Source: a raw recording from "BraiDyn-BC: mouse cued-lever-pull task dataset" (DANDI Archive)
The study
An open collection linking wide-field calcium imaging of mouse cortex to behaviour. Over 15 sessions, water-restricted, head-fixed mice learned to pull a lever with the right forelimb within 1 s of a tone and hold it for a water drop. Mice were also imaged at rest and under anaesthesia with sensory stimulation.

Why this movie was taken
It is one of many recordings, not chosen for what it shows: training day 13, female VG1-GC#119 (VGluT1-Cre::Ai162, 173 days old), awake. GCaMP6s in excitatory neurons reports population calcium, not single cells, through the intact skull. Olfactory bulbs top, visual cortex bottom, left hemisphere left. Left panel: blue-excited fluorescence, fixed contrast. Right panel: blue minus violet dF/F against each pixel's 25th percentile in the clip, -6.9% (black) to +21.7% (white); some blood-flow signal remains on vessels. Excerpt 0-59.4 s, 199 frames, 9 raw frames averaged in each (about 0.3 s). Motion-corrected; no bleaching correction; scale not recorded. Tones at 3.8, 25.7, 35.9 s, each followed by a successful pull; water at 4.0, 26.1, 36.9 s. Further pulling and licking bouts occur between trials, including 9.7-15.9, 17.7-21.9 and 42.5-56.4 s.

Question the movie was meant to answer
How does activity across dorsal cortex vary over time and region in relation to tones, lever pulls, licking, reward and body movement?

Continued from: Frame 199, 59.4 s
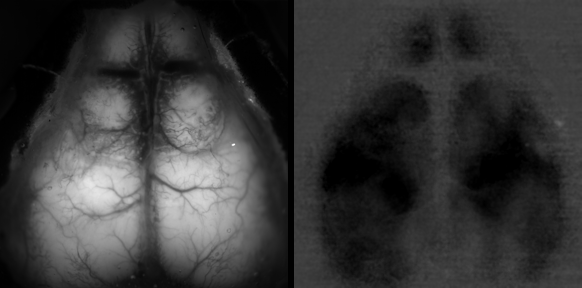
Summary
Excitatory populations across dorsal cortex share drive linked mainly to movement, licking and arousal, while regional inputs give each episode its own pattern. GCaMP6s reports the pooled result, smoothed over about a second. The cortex repeatedly switched between broad activation, regional states and troughs. It began active, with paired limb-area foci (0.0 s), fell into a trough by 2.1 s, and showed a frontal burst at 2.4 s, before any cue or recorded contact. Nearly all cortex was active soon after each pull and water drop (4.2, 26.7, 37.2 s). Activity then narrowed to limb somatosensory areas, held while pulling and licking lasted or nearly so, and declined. Broad activation also followed pulls or licks without a tone (9.9, 34.5, 53.4 s), so the task cue is not required. Troughs fell in the pauses between contact episodes (20.4, 45.0, 51.9–52.5 s); two sharp, paired posterior, probably visual, bursts also came in pauses (19.8, 32.7 s). After the last episode, lateral frontal cortex fell by 58.2 s, and bilateral sensorimotor cortex ended in a deep dip at 59.4 s.

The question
The movie answers partly. Activity follows movement closely: of 44 frames in which mean cortical activity was below its low baseline, 37 had no lever or lick contact and the other seven straddled the start of one, and activity averaged over 2 s rose and fell with body movement (correlation 0.77). The third trial separates cue from action best: the frontal fall had begun before the tone and continued to 36.6 s, and broad activation came only with the pull, licks and water at 36.9–37.2 s. No clear auditory response appeared. Right pulls gave no consistent left advantage: the left forelimb area led at 27.0–27.9 s, but right limb areas led early in trial 1. Pull, licking, reward and posture cannot be separated with three trials, all successful, with pulls and licks nearly always together, and slow GCaMP6s. Midline venous flares at contact onsets, once with little cortical activation (31.8 s), show that some signal is not firing.

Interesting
1. Both posterior, probably visual, areas activate while limb or frontal cortex is low (19.8, 32.7, 48.6 s), the first two in pauses between contacts. They may share visual or thalamic input, or spontaneous callosal coupling. The pattern is fairly certain, the cause unknown. Test: record in darkness with pupil and eye tracking, and map the visual areas.

2. Olfactory bulbs lag behind behaviour and cortex: they rose on average from about 2 to 6% in the 1.2 s after pulling and licking stopped, as at 12.9, 44.4, 54.3 and 57.6 s, whether cortex was active or suppressed. Sniffing resuming after licking could drive this; displacement or blood volume could also contribute, since one fall took 0.3 s. Confidence is fairly high for the timing, low for sniffing. Test: measure nasal airflow, with a calcium-insensitive fluorophore as control.

3. Retrosplenial cortex is spared or rises while limb areas are low, sometimes just before movement (3.6, 20.1, 31.2, 55.5 s), which could mean opposed internal and sensorimotor drive. Confidence is low to moderate: both fall together at 54.6 s, many movements lack this lead, and vascular signal may add. Test: correlate the regions over many sessions with full haemodynamic correction and body video, then record spikes in both.

